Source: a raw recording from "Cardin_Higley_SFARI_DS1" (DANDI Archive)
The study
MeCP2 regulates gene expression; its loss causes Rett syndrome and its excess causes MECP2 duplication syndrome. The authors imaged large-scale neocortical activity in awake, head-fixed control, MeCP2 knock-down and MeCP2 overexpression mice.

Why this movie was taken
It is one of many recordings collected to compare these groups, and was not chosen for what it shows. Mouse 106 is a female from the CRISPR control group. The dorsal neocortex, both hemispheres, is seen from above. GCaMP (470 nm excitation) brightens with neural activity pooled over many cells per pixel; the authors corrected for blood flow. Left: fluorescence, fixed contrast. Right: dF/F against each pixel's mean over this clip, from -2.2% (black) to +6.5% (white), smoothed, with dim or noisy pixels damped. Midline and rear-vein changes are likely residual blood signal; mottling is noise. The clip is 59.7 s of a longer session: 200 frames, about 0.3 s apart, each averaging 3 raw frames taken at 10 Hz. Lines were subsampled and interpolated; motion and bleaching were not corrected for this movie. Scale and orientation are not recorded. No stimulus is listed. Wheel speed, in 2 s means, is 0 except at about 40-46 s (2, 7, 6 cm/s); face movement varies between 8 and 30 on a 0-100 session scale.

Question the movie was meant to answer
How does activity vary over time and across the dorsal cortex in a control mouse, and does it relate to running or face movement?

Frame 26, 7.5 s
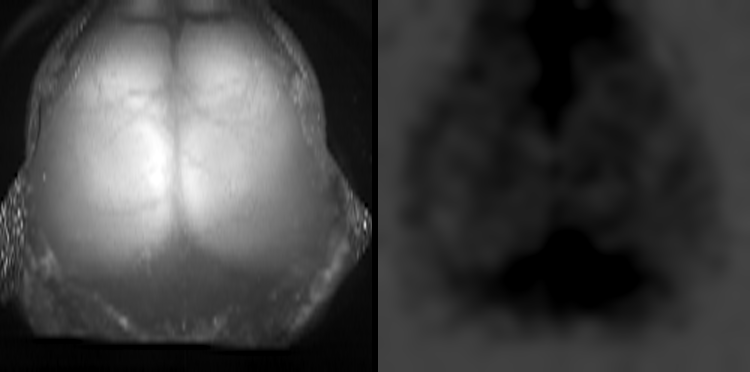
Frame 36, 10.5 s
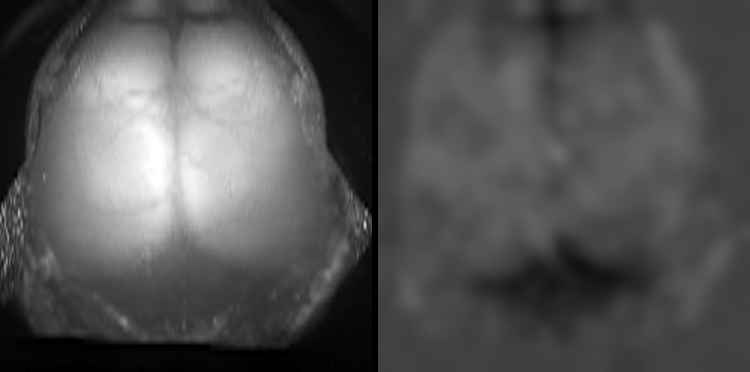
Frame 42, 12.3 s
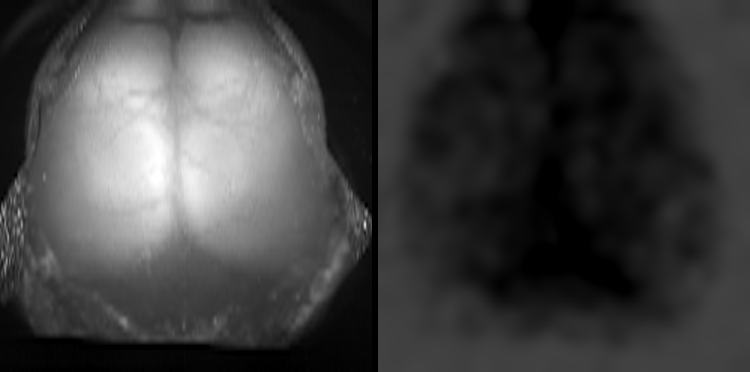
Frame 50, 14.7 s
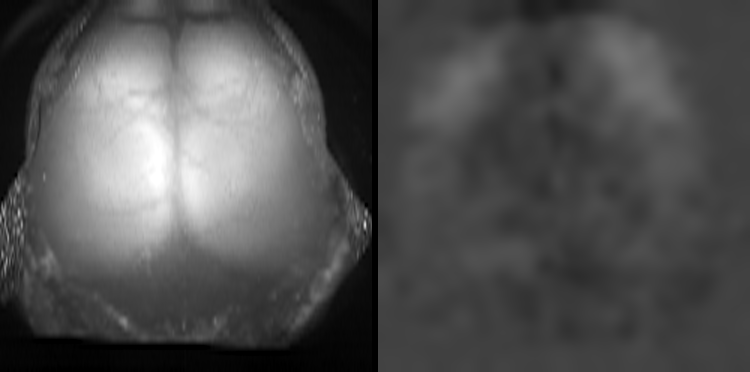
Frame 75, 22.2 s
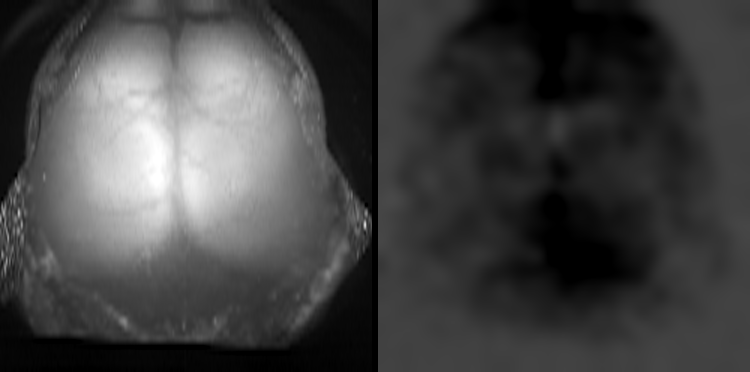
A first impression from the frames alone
A bilateral anterolateral network engages repeatedly at rest, about 2 s apart, growing each time. The notes record a small anterolateral rise at 12.6-12.9 s, and the frames show clearer ones at 14.7 s and 16.8 s, the last strongest, with little involvement of other cortex. Spacing is near 2 s. The wheel is still and mean face movement is low (12-15), so no listed behaviour explains it. Inference: a brief licking, whisking or postural sequence hidden by 2 s means, or internally generated premotor activity. Three events cannot establish a rhythm.

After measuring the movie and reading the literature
Paired frontal cortex flashes in a still mouse
While a head-fixed mouse stood still, matching patches at the front and side of both brain halves lit up together three times within five seconds, and the same paired pattern appears at irregular times in two of five other recordings, so it is a recurring event but neither a two-second rhythm nor a proven build-up.

The decisive tests of cause cannot be run here: there is no calcium-independent channel, no frame-aligned face video and no atlas. What follows is what the pixels show.

In this control mouse, standing still, two mirrored oblique patches at the front and side of the cortex brighten together at about 12.9, 14.7 and 16.8 s. All three reported events are real: 1.3-1.6% above posterior cortex, against at most 0.5% in the quiet stretch that follows, with maps agreeing at 0.82-0.84. The fluorescence panel shows them too. A movement-and-focus fit that leaves the patches out explains little of the three peaks, although it explains the left patch of onset frame 49 entirely. Sub-second duration and distance from veins argue against blood flow, without closing the point.

The two temporal claims fail. Raw brightness rises, but local contrast goes 1.38, 1.31, 1.64% and projection on the common map 1.05, 1.04, 1.07; only the third event is larger and longer. The spacing is 1.5 then 2.4 s, and power near 0.5 Hz does not exceed surrogates (p 0.09). Nor are there only three: a strict criterion finds two more single frames after the run, and broader rises occur at 3.3 s and 50-57 s.

By the same criterion the pattern recurs in 2 of 5 other movies: seven runs in mouse 102, a still knock-down animal, and two in mouse 404. It is absent in three, including the running movie of this mouse and two other controls that were often still. That is 3 of 6 movies and 3 of 5 mice, with thresholds set after seeing the events; it supports recurrence, not a general rule and nothing about genotype.

By position alone the region resembles lateral frontal and tongue-jaw motor cortex, active with licking and small jaw movements in published work. The best explanation is a bilaterally coupled orofacial or premotor event, driven by small acts lost in 2 s face averages or by internal activity; this is untested. Face-movement correlations point in different directions depending on the measure.

The nearest opened paper, PMC7332290, ties anterolateral cortex signals to licking trials, and recurring spontaneous motifs are established. The record is silent and no paper for the dataset was found. What is left as new is an isolated, untasked case of a known kind. Frame averaging and line subsampling could not make mirrored patches, but a one-minute excerpt can make three close events look like a sequence.

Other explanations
1) Haemodynamic residue (about 7%): expected to follow veins and last seconds. The events last 0.6-0.9 s and the rear vein is dark, but there is no control channel.
2) Brain movement, tilt or focus (about 7%): small at the three peaks, but explains the left side of frame 49 fully; in mouse 102 at most 0.70% at frames 50, 75, 136, 140 of 2.0-4.7%, but 1.14 of 3.02% on the left at frame 105. The 64-line sampling limits the test.
3) Global or illumination flicker: whole-field flashes exist, and the rear bone region correlates 0.89 with posterior cortex. It cannot make focal pairs but confounds raw peak height, hence 'growth'.
4) A true ~2 s rhythm or progressive recruitment (about 5%): spectral test p 0.09 here and 0.37 in mouse 102; strict-run spacing in mouse 102 is about 1-9 s with none near 2 s.
5) Quiet-wake or drowsy slow waves in frontal cortex: cannot be tested here.

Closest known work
NEAREST: PMC7332290 (opened at passages): mesoscale GCaMP in head-fixed mice; ALM signal accompanies licking bouts with orofacial, whisker and hindlimb movement; spontaneous signals also recorded. Same region and method; differs in being tied to licking trials. What is left as new is small: isolated bilateral AL events in mostly still, untasked mice of this dataset, 3 of 6 movies.
PMC6859494 (opened at passages): places tjM1 at about 2.1-2.4 mm lateral, 1.5-1.8 mm anterior to bregma; responses to spontaneous licks and small jaw movements. Rewarded licking, one hemisphere.
PMC8285666 (opened at passages): ALM and tjM1 activity around licking; task-driven.
PMC5328594 (opened at passages): spontaneous motifs in awake mice over a bilateral window; this frontal pair was not found in the passages.
PMC12871110 (opened at passages): recurring resting-state motifs in Shank3 mice; motif maps not seen.
PMC5401891 (opened at passages): slow-wave motifs; window did not reach far frontal cortex.
PMC6510533 (abstract only): ongoing fluctuations largely bilateral.

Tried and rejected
Phase-correlation registration returned exactly zero for every frame, had no positive control and was discarded for gradient fits. A negative relation between the spatially demeaned AL template and face movement in all six movies (-0.38 to -0.72) mostly vanished with absolute AL (-0.50 to +0.69) or AL regressed on posterior cortex (-0.05 to -0.46, one of six p<0.05), so it is not reported as a finding. A 3-MAD detector found only the third event. An autocorrelation point at 2.7 s in this movie (0.08 against a surrogate limit of 0.03) is isolated and unsupported by the spectral test. The template was not registered to other mice, so its projections there are weaker evidence than the strict ROI counts.
PROCESSING: averaging 3 raw frames, keeping every 4th line and 5 px smoothing cannot create a mirrored focal pair, but hide onset order and durations under 0.3 s and could alias fast licking. The clip mean includes the run, which shifts the zero level; damping of dim pixels changes edge amplitudes and left-right comparison. A 60 s excerpt can make three close events look like a sequence.

